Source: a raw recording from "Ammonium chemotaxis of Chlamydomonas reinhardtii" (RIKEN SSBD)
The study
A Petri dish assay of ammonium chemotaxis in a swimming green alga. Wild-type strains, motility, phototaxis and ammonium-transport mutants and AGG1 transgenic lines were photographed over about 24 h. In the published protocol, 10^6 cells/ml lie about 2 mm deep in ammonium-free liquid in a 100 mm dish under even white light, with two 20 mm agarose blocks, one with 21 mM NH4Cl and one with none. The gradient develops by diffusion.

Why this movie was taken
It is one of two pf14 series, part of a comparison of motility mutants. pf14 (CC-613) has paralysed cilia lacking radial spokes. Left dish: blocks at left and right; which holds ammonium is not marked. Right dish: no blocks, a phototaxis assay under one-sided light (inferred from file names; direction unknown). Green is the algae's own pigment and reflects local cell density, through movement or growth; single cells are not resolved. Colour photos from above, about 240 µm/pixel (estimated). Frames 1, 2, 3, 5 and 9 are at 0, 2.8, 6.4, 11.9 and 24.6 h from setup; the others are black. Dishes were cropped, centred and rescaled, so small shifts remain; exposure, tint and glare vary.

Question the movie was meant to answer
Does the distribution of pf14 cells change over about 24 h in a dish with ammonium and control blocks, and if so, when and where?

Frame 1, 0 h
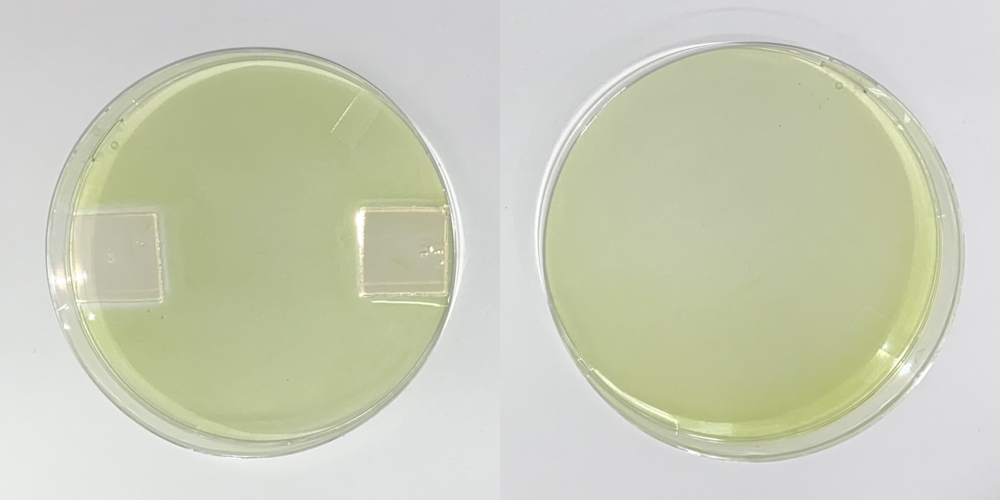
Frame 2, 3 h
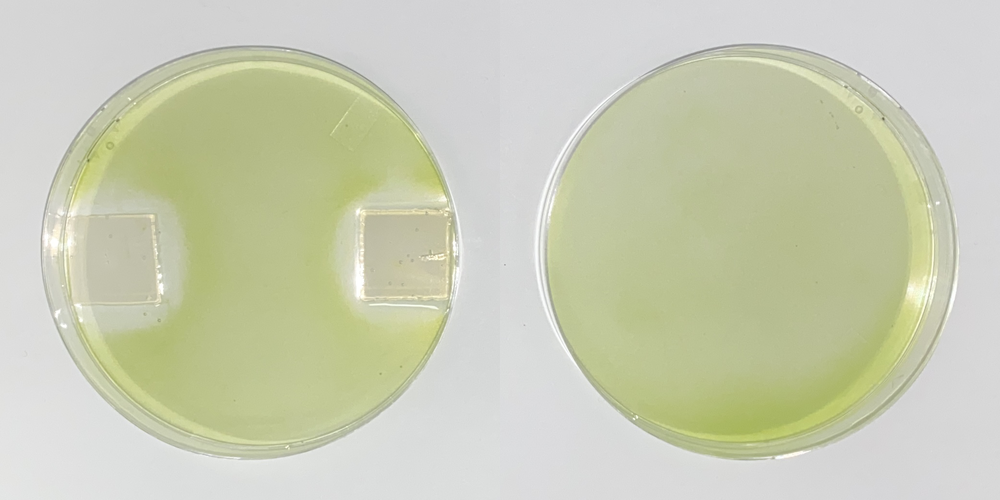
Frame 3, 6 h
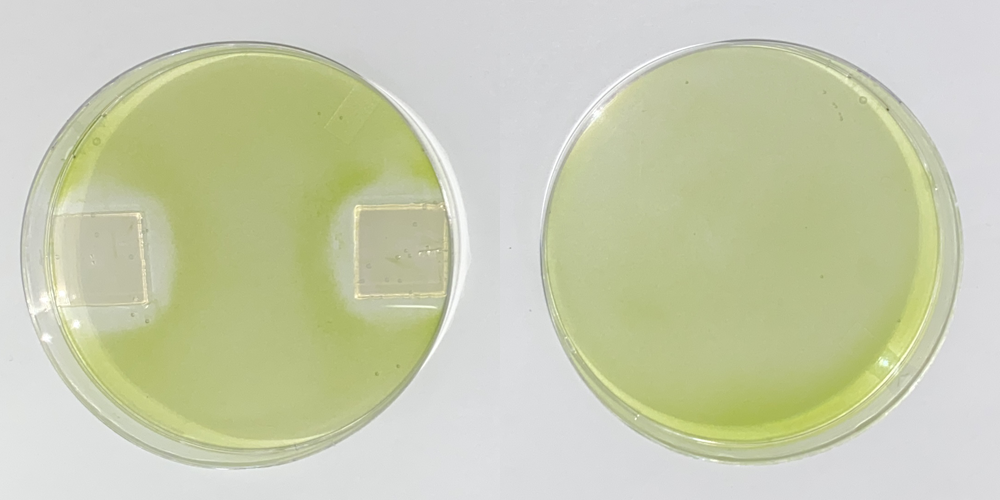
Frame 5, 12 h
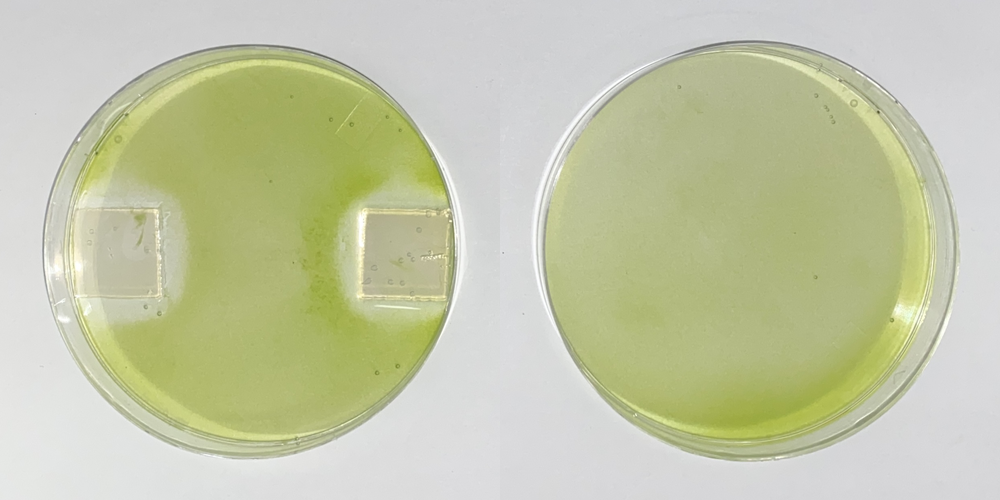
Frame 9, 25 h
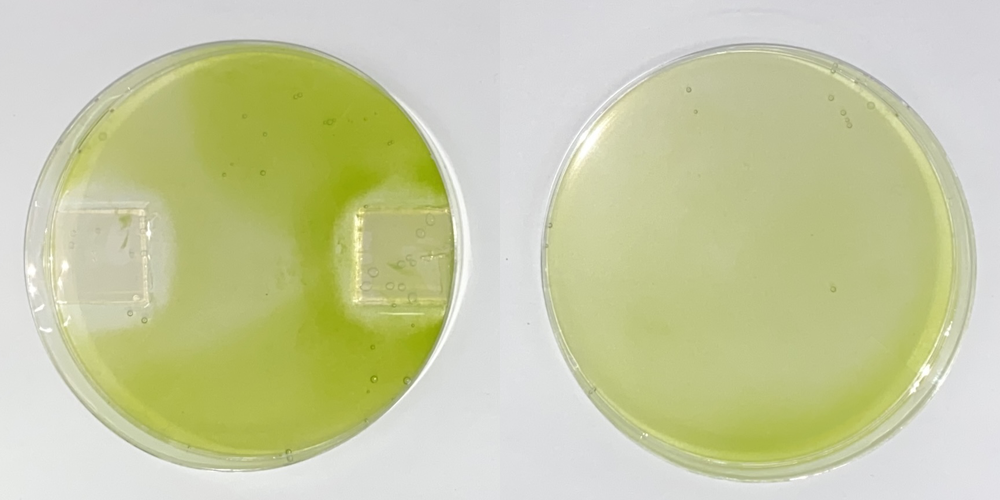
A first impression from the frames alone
Paralysed cells are cleared from matching moats around both blocks within 3 h, and the moats then stay fixed. The frames show no moat at 0 h, one of about 6-7 mm (per the notes) around each block at 3 h, and little change in width to 25 h, even while the layer outside the right moat greens strongly. Cells lacking radial spokes should not swim, and only one block holds ammonium, so the clearing is neither swimming nor a plain ammonium response. Slow flow at the blocks is one explanation. Another, not in the notes, is diffusiophoresis or diffusio-osmosis along the dish floor, driven by other solutes exchanged between unequilibrated agarose and medium. NH4+ and Cl- diffuse at nearly equal rates, so NH4Cl should add little diffusion potential, which could explain the similarity. The same clearing would be a confounder in dishes of swimming strains.

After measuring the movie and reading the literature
Agarose blocks clear non-swimming algae from their surroundings
In five of five dishes, algae with paralysed cilia became sparse for roughly 4-8 mm around both agarose blocks, of which by protocol only one held ammonium, and the zones did not widen over the following day; slow water flow along the dish floor is the likeliest cause but was not observed.

What is seen: algae with paralysed cilia become sparse around both agarose blocks. The first photo after setup shows this at 10 of 10 blocks in 5 of 5 dishes (2 pf14, 3 pf18), strongly at nine and weakly at one. Where a setup photo exists (4 dishes) the zone is absent at 0 h and present by 2.3-2.9 h. In the main dish it measures 7.2 and 6.2 mm at 2.8 h and 6.7 and 5.8 mm at 24.6 h, while the layer outside the right block greens several-fold. A green rim forms as the zone empties, roughly balancing the loss in the main dish. Block-free dishes show no such clearing. Tint and edge placement do not explain it.

Two parts of the description need narrowing. The moats match in the pf14 dishes within error, but in 3 of 3 pf18 dishes the right one is 2.4-2.6 mm wider. And the right moat narrows in 4 of 4 series, by 6-32%. The right side is also where cells later green, so ammonium salt may add to the clearing even though it is not needed for it.

What is untested is the cause. Nobody imaged flow, and killed cells, beads and equilibrated blocks are missing. One block lacks ammonium by protocol, so ammonium taxis cannot be the sole cause. The first reader proposed slow flow or solute-driven drift. Both blocks were made in the cells' own medium, and steady diffusive exclusion should widen threefold over the day, while measured widths changed by mean factors of 0.95 and 0.84; this weakens solute drift without excluding a short-lived gradient. Slow floor flow fits better: blocks came from 4 C and are about as thick as the liquid, a tiny density difference is enough by a scaling estimate, and the authors' dye spread 32 times faster than the published diffusion coefficient. They blame image processing. Against flow, the same estimate gives much too long a reach for larger density differences, so the arrest must be assumed. A single disturbance during setup also remains possible, because nothing was photographed in the first 2.3 h.

The source paper (PMC10319813) shows pf14 dishes according to its caption, but the passages read do not discuss moats, and its source/sink ratio over about 1 cm would largely cancel them. The nearest precedent opened is PMC2857857: non-motile bacteria form clearing zones around chemical plugs. New here is clearing in open liquid, also at the blank block, that stops widening early. It is a new case of a known assay hazard: a clear zone at a block is not in itself evidence of repulsion.

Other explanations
(1) Diffusiophoresis or diffusio-osmosis from other solutes (first reader), about 15%. For: gel exclusion zones exist (PMC7404113); a fading gradient plus cell sticking could halt growth. Against: both blocks were made in TAP-N, the medium of the cells; reach sqrt(Gamma t) at 2.8 h is 1.0-3.2 mm for assumed mobilities 100-1000 um2/s; steady diffusive growth predicts about 3-fold widening, measured mean ratios 0.95 and 0.84. (2) One-off disturbance at block placement or a burst of cold fluid within minutes, about 15%. For: early formation then fixity; blocks from 4 C. Against: no moat in the setup photos; but nothing was photographed from 0 to 2.3 h, so timing cannot exclude it. It is separate from sustained flow in cause, similar in consequence. (3) Gliding or residual motility, about 5%. For: 0.6 um/s is within what gliding cells can do (established knowledge). Against: cells would have to leave both blocks; pf14 and pf18 behave alike. (4) Bleaching or lysis near agarose, about 3%: the balanced deficit and rim argue against, in the main dish only. (5) Optical effect of meniscus or glare, about 2%: absent at 0 h, stable background index. (6) Water oozing from the block: a full-depth moat of about 0.6 ml would need most of a 0.8 ml block, which does not visibly shrink (inference); negligible.

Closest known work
PMC2857857 (opened), the nearest: chemical-in-plug assay; non-motile H. pylori (motB) makes the same clearing zones as wild type. Same: motility-independent clearing around a gel plug in a chemotaxis assay. Differs: bacteria in soft agar, no clearing at blank plugs, grows with time and concentration, no rim, cause unexplored. Left as new here: an open-liquid algal assay, clearing also at the blank block (by protocol), early and not widening, with a rim. PMC7404113 (opened by keyword): review of exclusion zones at hydrophilic gels, favouring diffusiophoresis; beads and Nafion, diffusive growth; notes convection at vertical surfaces. PMC10319813 (source, opened): same dishes, clearing not described in passages read. PMC11621555 (opened by keyword): same group's lane assay, called flow-free; pf18 response reduced; dye D 7.5e-5 cm2/s said to agree with the reported value; no clearing in passages read. PMC9140229 (abstract only): exclusion zones of tens to hundreds of um, far smaller.

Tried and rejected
Automatic block-edge search failed on faint edges (a check stopped at other2); replaced by hand-seeded edges refined within 8 px and tested with +/-1 mm shifts. The 1-D mid-line balance at 2.8 h showed less excess than deficit (-4.5/+3.5, -3.8/+1.4); the 2-D balance is closer in main but is unusable for pf18 11_22 right, where cells were already uneven at 0 h (excess 2376). Near/peak ratios on the right fall or stay low partly because the rim greens. ln(G/B) is not calibrated to cell number. Which block holds ammonium is inferred from late greening. Searches for convective redistribution of settled cells and for hydrogel buoyancy flow gave no direct match.

